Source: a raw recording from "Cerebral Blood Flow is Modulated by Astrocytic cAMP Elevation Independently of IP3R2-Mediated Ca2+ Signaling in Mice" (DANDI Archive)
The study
The authors ask whether a cAMP rise in astrocytes, the cells that wrap the brain's blood vessels, changes vessel diameter, and whether this needs calcium release through the IP3 receptor type 2. bPAC, a bacterial enzyme that makes cAMP under blue light, was expressed in mouse cortical astrocytes by AAV. Other recordings image astrocyte calcium or labelled plasma, with control and knockout mice, startle or whisker stimulation.

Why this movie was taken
It is one of several recordings of the astrocyte cAMP indicator in bPAC mice given a 25 ms blue pulse. Male C57BL/6j, 11 weeks, ketamine-xylazine anaesthesia; somatosensory cortex from above, one-photon macroscope. Left: Pink Flamindo fluorescence (brighter when cAMP rises); vessels are dark, single cells are not resolved. Right: smoothed brightness change from the first 18 s (mid-grey none, white brighter, black dimmer; -12.4 to +12.4%). The pulse is expected at about 19 s, but its time is not stored in the file. An excerpt of 150 frames, 0 to 119.2 s, 0.8 s apart, each averaging four raw frames. Motion and bleaching are uncorrected; blood volume, movement and bleaching also alter brightness. Scale not recorded; the picture may be rotated or mirrored.

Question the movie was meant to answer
Does the indicator's brightness change around the expected pulse and, if so, when, where, in which direction and for how long?

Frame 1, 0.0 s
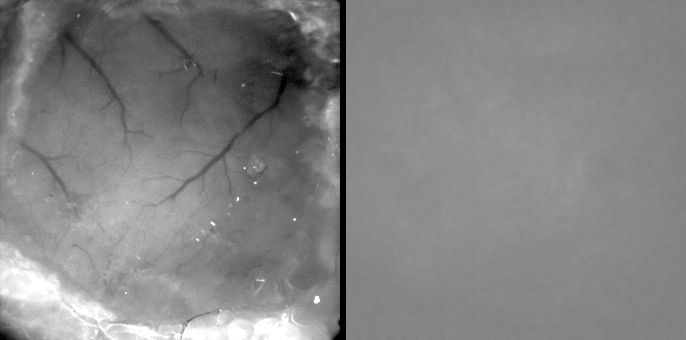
Astrocytes fill the cortex beneath this window, and their endfeet wrap its blood vessels, placing them between neurons and the muscle or pericytes that set vessel diameter. Their cAMP normally reflects a balance between adenylyl cyclases, driven by receptors such as those for noradrenaline, and phosphodiesterases that break it down. Here bPAC adds a light-driven cyclase: a brief blue pulse should make it convert ATP to cAMP inside astrocytes, bypassing the receptors. From other work, bPAC stays active for seconds after the light ends, so cAMP could keep climbing well beyond 25 ms. Pink Flamindo, which brightens on binding cAMP, should report this as a signal pooled over many unresolved cells.

The cortex is now before the expected pulse, in its anaesthetised baseline. Branching surface vessels stand out dark, probably because blood carries no indicator and haemoglobin absorbs light, while the tissue between them glows unevenly, which may reflect indicator expression, illumination or overlying tissue rather than resting cAMP. The change map is nearly uniform and only slightly above the baseline average, with no distinct active patch. So small and widespread an offset at the very start fits bleaching over the baseline period better than a local cAMP event.

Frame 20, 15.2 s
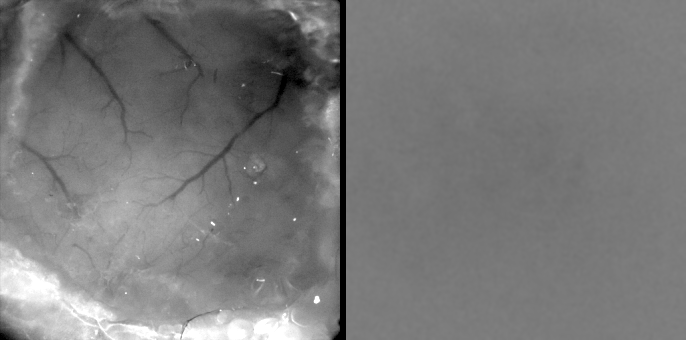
The astrocytes remain in their pre-pulse baseline, with no sign of a cAMP rise. Pink Flamindo instead dims slowly and steadily across the whole window, passing from slightly above the baseline average through about zero near 8 s to slightly below it, an average fall of roughly 2%. A gradual decline spanning tissue and vessels alike supports the earlier reading of bleaching under continuous excitation.

The dimming is already uneven: the bright central cortex around the large branching vessel loses about 3%, the window's edge under 1%. Probably the fractional loss is greatest where indicator supplies most of the light or excitation is strongest, but a slow rise in blood volume, absorbing more light, or a small fall in resting cAMP could add to it. The surface vessels keep their course and apparent width, so no vessel response is evident at this resolution. A cAMP rise need not lift the signal above baseline to be real; against this downward drift, a small one would first appear as a pause in the decline.

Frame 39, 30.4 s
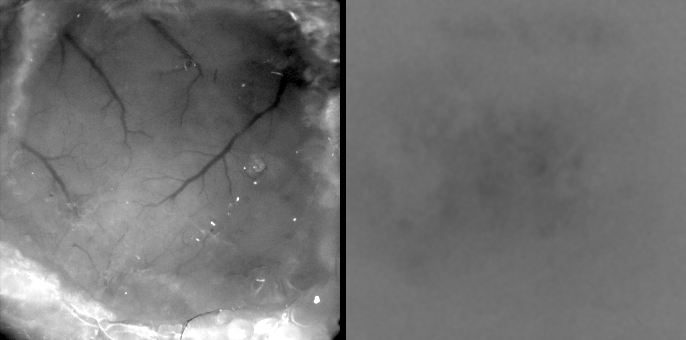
The astrocytes now give a small, brief Pink Flamindo brightening, the expected direction for a cAMP rise, set against the continuing downward drift. From about 19–20 s the dimming stops across the cortex and the signal climbs by 0.1–0.3% until about 21–22 s, most visibly in patches beside the centre. It then falls again, yet through 30 s stays roughly 0.5–1% above its own trend in the labelled cortex, while bone and the window's edge hardly respond.

The timing fits the expected pulse, and a rise over a few seconds suits bPAC: after a 50 ms flash in neurons its cAMP-driven currents peak near 1 s and halve in about 10 s (PMC8522238). A blue-light effect on the indicator itself is possible, because other mApple-based indicators brighten transiently under blue light (PMC4846379), although Pink Flamindo alone did so little in HeLa cells (PMC5544736).

By 30.4 s the centre is 3–4% below baseline. Part of the renewed fall is this excess beginning to fade onto the earlier drift, so it need not mean more blood or less cAMP.

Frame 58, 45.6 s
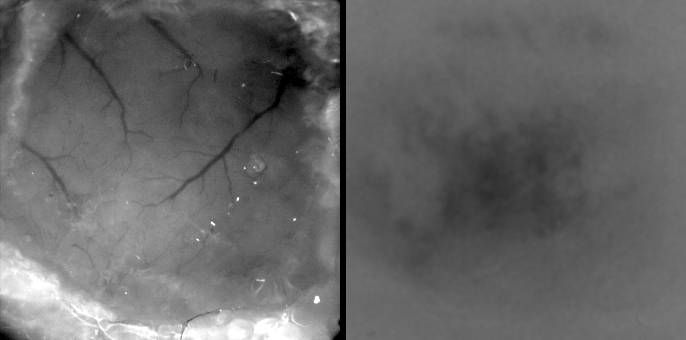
The astrocytes' brief Pink Flamindo excess fades between about 31 and 40 s, returning the cortex to its downward trend; if it reports cAMP, breakdown has caught up roughly 15–20 s after the expected pulse. The central signal continues from roughly 4% to 7–8% below baseline at its deepest, against 1–2% of further loss in most surrounding tissue.

The deepening pattern stays in place without spreading as a wave. It largely follows tissue that was brightest at the start and already dimming fastest before the pulse, so bleaching of a patchily expressed indicator probably explains much of it. Bleaching alone is not a full account, because tissue beyond the large vessel's tip now falls slightly faster than before the pulse while its flanks slow down. Blood in unresolved small vessels, acidification or lower cAMP could add to the loss there.

The large branching vessel crosses this area as a faintly paler line and keeps its width. Since blood carries no indicator, it would be expected to lose less than labelled tissue, so this does not identify a vascular cause.

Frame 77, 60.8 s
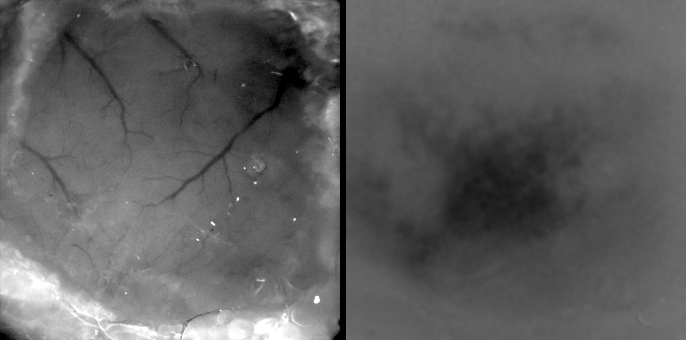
The central cortex keeps losing Pink Flamindo signal, with no second brightening about 42 s after the expected pulse. Loss there goes from about 7% to 9–10% below baseline at its deepest; it slows a little after 56 s but does not level off. The surrounding cortex loses about another percent, the smaller dim patch beside the centre about two.

The deepest loss now lies around the far end of the large branching vessel, while tissue farther back along it changes less. A paler island and the smaller dim patch keep their borders, so the loss strengthens in a largely fixed territory, as expected if AAV expression and illumination set how much indicator can bleach. The vessel still shows no clear widening. With the brief excess already gone, this slow loss is a separate process from it. Persistent small-vessel filling, an acid shift or a true cAMP fall could contribute, but brightness alone cannot separate them from bleaching.

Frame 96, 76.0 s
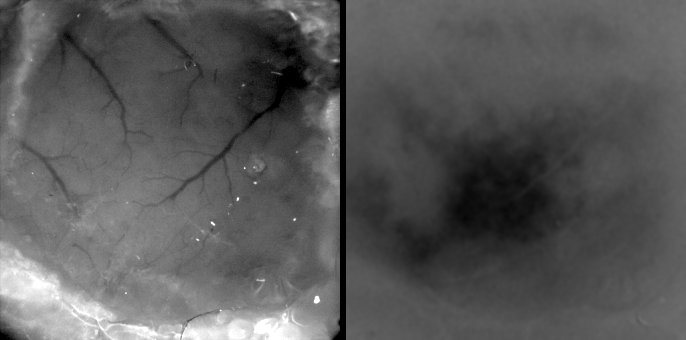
The central cortex goes on losing Pink Flamindo signal and has not recovered about 57 s after the expected pulse. Signal there slips steadily from about 9% to roughly 11% below baseline. The surrounding tissue falls by about half to one percent, the smaller dim patch by nearly two, and the dim territory largely keeps its borders.

From other work, bPAC-driven currents in neurons halve about 10 s after a brief flash (PMC8522238), so its cAMP production should be nearly over. A fall that still deepens therefore does not track the enzyme. It has continued in much the same tissue since before the pulse, which favours light-driven bleaching as the main cause; blood pooling in small vessels, acidification or lower cAMP remains possible as an addition.

The large branching vessel's paler trace persists in the dim centre, and its width is unchanged, so this vessel gives no sign of either dilation or narrowing.

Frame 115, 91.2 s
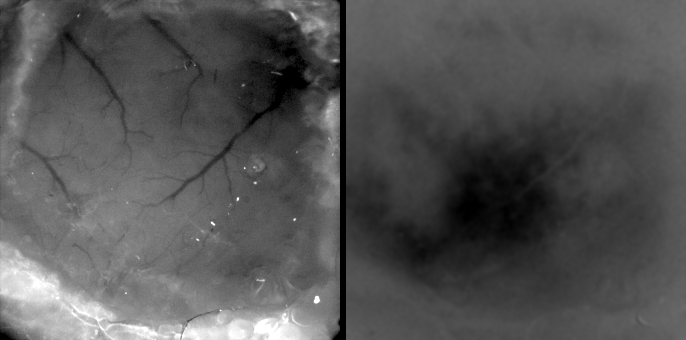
The central cortex still loses Pink Flamindo signal faster than its surroundings and shows no recovery about 72 s after the expected pulse. Its signal falls from about 11% to 12–12.5% below baseline, while the tissue flanking the large vessel drifts down by about half a percent and the outer cortex by up to one. The local loss is therefore slowing but has not stopped. The deepest point lies just beyond the tip of the large branching vessel, where the map now reaches its lower limit.

A loss that decelerates without reversing is what bleaching toward a less bleachable remainder would give. Small vessels staying dilated, lasting acidification or lowered astrocyte cAMP cannot be excluded. Tissue displacement is unlikely to contribute much, because the vessels stay in register. The large vessel keeps its width and its faint paler trace.

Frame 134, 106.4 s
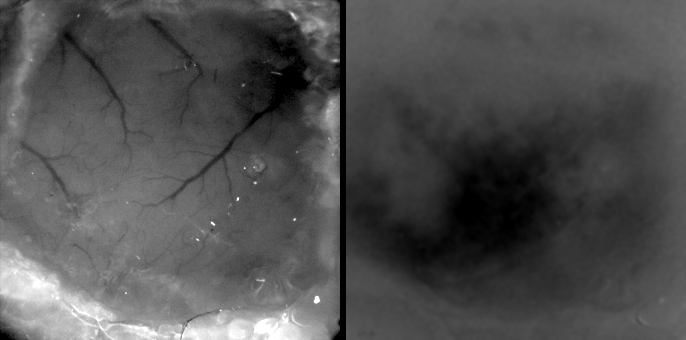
The central cortex still shows no recovery of Pink Flamindo signal about 87 s after the expected pulse, but it has now nearly stopped diverging from its surroundings. The deepest tissue loses only about another 0.6%, reaching roughly 13% below baseline, beyond the map's lower limit and so readable only from the fluorescence itself. Its flanks lose a similar half percent, the smaller dim patch about 0.8%, and some outer cortex up to 0.9%.

Deep loss that slows first in the fastest-dimming tissue, while slower tissue catches up, resembles depletion of the readily bleached indicator more than a growing vascular or cAMP response. It does not rule those out.

The large branching vessel's paler trace looks weaker at 106.4 s, but the difference is only about 0.1% and within its usual fluctuation. The vessel's width does not change, so this says nothing reliable about blood content.

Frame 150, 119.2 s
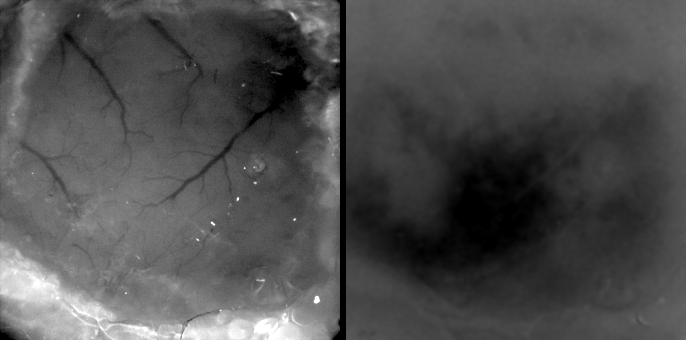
The central cortex ends the excerpt about 100 s after the expected pulse without recovering its Pink Flamindo signal. The deepest tissue settles at about 13% below baseline in the fluorescence, past the map's lower limit, and loses only another 0.3% in this interval; some outer cortex loses slightly more. The large branching vessel keeps its faint paler trace and its width.

Overall, the astrocytes' likely cAMP response was small and early: a pause and slight brightening from about 19–20 s that lasted some 15–20 s above the trend. The large, lasting loss is a separate process, begun before the pulse and largely following the brightest tissue, so bleaching probably dominates it. Its modest speeding-up beyond the vessel's tip after the pulse remains unexplained: blood in small vessels, acidification, lowered cAMP or the indicator's own photochemistry could contribute. Blood-volume, no-pulse and no-bPAC controls would be needed to separate them.

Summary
Astrocytes contact cortical vessels through their endfeet. bPAC should let blue light raise their cAMP without receptors, and Pink Flamindo should brighten in response. From 0 to 15 s the cortex dims by about 2% on average and 3% in its brightest tissue, consistent with bleaching. At about 19–20 s this decline stops and the signal rises by 0.1–0.3%, then stays roughly 0.5–1% above its own trend until about 31 s and rejoins it by 35–40 s. Dimming continues: the deepest tissue is about 4% below baseline at 30.4 s, 9–10% at 60.8 s, 12–12.5% at 91.2 s and 13% at 119.2 s, without recovery. Surrounding cortex falls to about 5–8%.

Two processes therefore overlap: a brief brightening, probably the bPAC-driven cAMP rise, and a large slow loss, probably mostly bleaching. The surface vessels do not visibly widen. Four other bPAC mice brighten at the same time; three lose only 1–2% on average over the whole excerpt, so the deep loss is not an obligatory part of the response, while the fourth also loses about 14% at its deepest.

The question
Answered in part. Brightness does change at the expected pulse, upward: a small, broad rise over the labelled cortex, absent from bone, begins at about 19–20 s, and the signal stays above trend for 15–20 s. It is easy to miss because bleaching cancels most of it; the 15.2, 20.8, 23.2 and 30.4 s frames show the pause and renewed fall. The later frames show lasting loss, deepest beyond the tip of the large branching vessel. The movie does not prove that cAMP caused the rise: the pulse time is unstored, and no mouse without bPAC is shown. Other mApple-based indicators can brighten transiently under blue light (PMC4846379), although Pink Flamindo alone did so little in HeLa cells (PMC5544736).

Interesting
1. The lasting dim territory overlaps the brightest baseline tissue and the tissue already dimming fastest before the pulse, yet spares a paler island. Its borders probably follow indicator expression or illumination. Overlap: confident; cause: moderately sure. Map indicator and bPAC histologically, and repeat without the pulse.

2. Tissue beyond the large vessel's tip dims about 20% faster at 35–56 s than before the pulse, while tissue nearer the vessel slows by about half. Simple bleaching should only slow, so small-vessel blood, acidification, lower cAMP or indicator photochemistry may add to it. Difference: moderately sure; cause: unsure. Record haemoglobin reflectance and a cAMP-insensitive indicator.

3. The dark zone where this vessel meets the window edge seems to grow steadily, but the signal there falls by only about 3%. An already dim corner is sinking below the display's black level, so it is not evidence of blood pooling. Confident. Viewing the unscaled intensity would confirm it.

